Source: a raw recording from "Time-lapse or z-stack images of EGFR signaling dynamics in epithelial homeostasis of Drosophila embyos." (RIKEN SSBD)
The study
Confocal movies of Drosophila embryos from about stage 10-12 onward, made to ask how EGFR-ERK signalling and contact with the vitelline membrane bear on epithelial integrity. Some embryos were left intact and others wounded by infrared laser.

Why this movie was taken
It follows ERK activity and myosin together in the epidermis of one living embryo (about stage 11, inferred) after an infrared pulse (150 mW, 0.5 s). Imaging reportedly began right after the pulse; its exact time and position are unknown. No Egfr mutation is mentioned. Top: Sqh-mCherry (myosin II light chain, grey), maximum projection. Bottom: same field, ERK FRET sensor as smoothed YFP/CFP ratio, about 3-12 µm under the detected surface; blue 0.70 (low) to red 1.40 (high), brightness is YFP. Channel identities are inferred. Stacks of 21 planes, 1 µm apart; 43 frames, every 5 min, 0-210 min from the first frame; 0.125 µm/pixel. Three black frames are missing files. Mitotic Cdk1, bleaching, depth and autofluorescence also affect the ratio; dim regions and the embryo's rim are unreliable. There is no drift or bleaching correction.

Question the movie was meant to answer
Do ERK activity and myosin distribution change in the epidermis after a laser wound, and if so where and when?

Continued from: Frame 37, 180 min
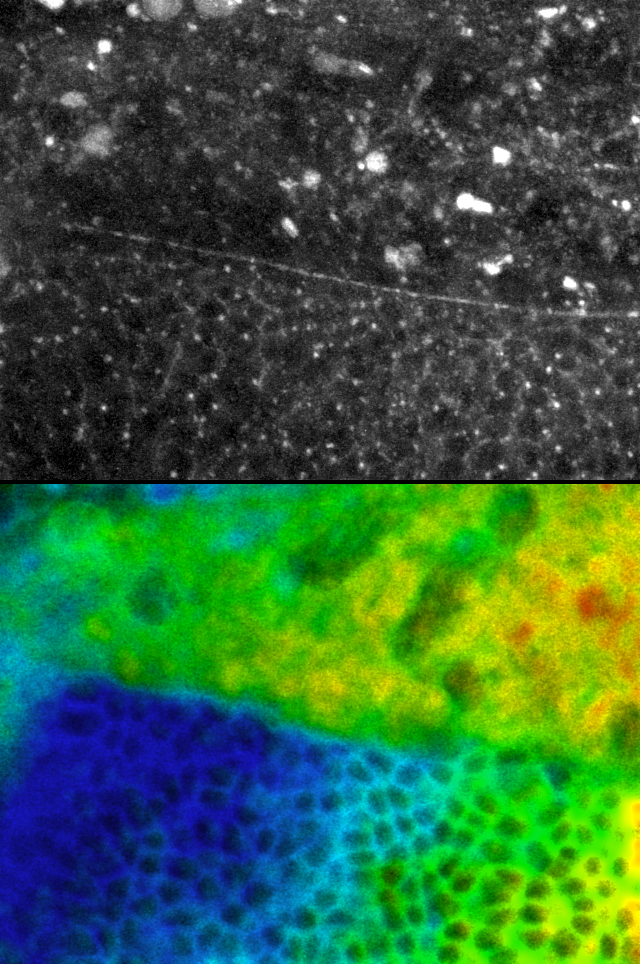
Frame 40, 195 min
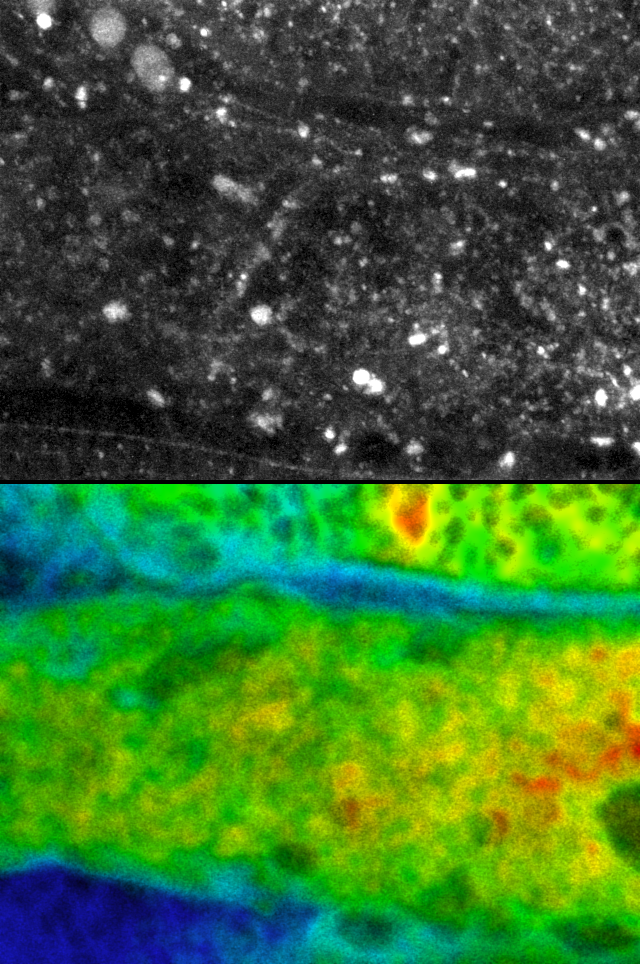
The embryo is probably rolling or retracting its germ band, carrying the amnioserosa across the imaged area and bringing in epidermis from the opposite side. The leading-edge cable and a pair of bright Sqh bodies both move more than 20 µm in the same direction, so the bodies travel largely with the tissue rather than crawling. A second sheet of small nuclei enters by 190 min, leaving the amnioserosa as a strip about 35-40 µm wide between two epidermal borders. This strengthens its identification.

The cable stays continuous but fainter until it leaves view; depth may explain the dimming better than lost tension. The opposite border shows only faint Sqh lines beside a dark furrow, with a narrow low-ratio band that could be folded or deeper tissue.

The amnioserosa keeps its high ratio. In the new epidermis, a nucleus-free high-ratio patch about 5 by 8 µm could be a mitotic cell or local ERK activation. The wound is absent, so these changes say nothing about healing.

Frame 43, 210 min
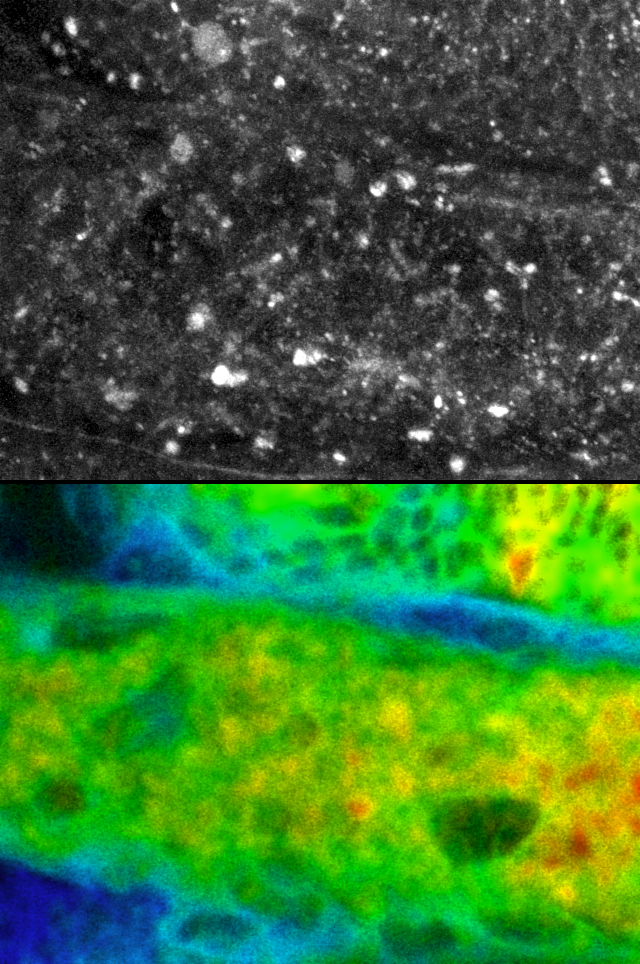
The opposite epidermis is sliding past the central strip, as expected if the germ band is retracting over the yolk, though rolling may add to the motion. Its high-ratio cell and low-ratio border band shift about 11-14 µm one way over 15 min, while the bright Sqh pair and a large nucleus in the strip move steadily the other way by about 17 µm.

That nucleus, about 13 by 8 µm and irregular, lies in mottled material without visible cell borders. I should correct my reading: the strip is perhaps mainly yolk beneath thin amnioserosa, whose flattened cells may be the low-ratio margins with oval nuclei. Its high ratio could then reflect yolk autofluorescence rather than ERK.

The leading-edge Sqh line, nearly out of view by 205 min, returns faint but continuous, so the cable endured. The high-ratio epidermal cell persists as a smaller wedge without rounding, making mitosis less likely.

With the wound out of view, the movie supports early, transient ERK elevation and patchy margin myosin, without observed closure.

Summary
The epidermis is an epithelium in which junctional myosin II carries tension and ERK relays survival and behavioural signals. At 0 min its ERK reading is already uneven, with one saturated patch. By 10 min a wound of about 25 by 20 µm is distinct, bordered by a high-ratio rim and a nearly continuous Sqh arc on one side. The whole field's ratio then falls, but the rim stays roughly 0.1 above tissue a few cells away until 45 min. The excess weakens at 55-90 min and has nearly gone by 95-110 min.

Margin myosin is strongest on the near side at 10-30 min, then patchy. It shifts into a curved far-side streak by 110 min and a longer arc at 140-150 min, which splits by 170 min. The opening remains about 18-20 µm across at 140 min, and the wound is out of view from 180 min. Surrounding tension probably balanced whatever pull the margin made.

Development continued. A slit opened in the former high-ratio patch, nearly closed by 65 min and briefly widened again (75-80 min). A cell cluster probably divided (80-110 min). The epidermal border carried a smooth Sqh line at 90 min, in segments from 105 min and joined into a leading-edge cable by 145-150 min. From 190 min the opposite epidermis entered, probably through germ-band retraction or embryo rolling.

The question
Partly. From 0 to 10 min, cells at the near margin raise their ERK ratio by about 0.15-0.2, against 0.03-0.04 farther away. The local excess lasts about an hour and a half, with no second rise while visible. This resembles older embryos, where phosphorylated ERK around wounds peaks near 30 min, is lower at 1 h and undetectable at 2 h (PMC3226689). Myosin gathers unevenly at the margin at 10 min, becomes patchy by 45-65 min, forms a partial arc at 140 min and fragments by 170 min. No closing purse string appears.

Attribution to the wound is likely but not certain. There is no pre-pulse frame or unwounded control, high-ratio areas already existed at 0 min, and ratios fell across most of the field, so bleaching may contribute. Movement and changing depth also limit the record. The final fate of the wound is unanswered.

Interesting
First, the saturated ERK patch at 0 min later contains a slit (35-80 min). This could be a tracheal pit, since ERK is phosphorylated in tracheal placodes before invagination and not in a rhomboid mutant (PMC6707767). Confidence is moderate to low, since a groove or tear fits too. A trachealess reporter and a Rhomboid mutant, imaged unwounded, would test it. A separate pair of cells also raises its ratio from 35 to 65 min with nuclei intact, which favours local ERK signalling over mitosis.

Second, the leading edge joins a continuous cable at least 65-70 µm long while the nearby wound margin fragments (140-170 min). I am fairly confident of the cable. That it competes with the wound for myosin or opposes closure is a guess. Laser cuts in the cable, with recoil measured, and wounds made farther away would test this.

Third, epidermis near the wound has the lowest ERK reading at 170 min, suggesting a refractory state or developmental patterning. Confidence is low: high readings recur on the same side of the field as tissue moves through, so depth may create the gradient. Tracking cells with a nuclear-translocation ERK reporter, in wounded and intact embryos, would separate these.

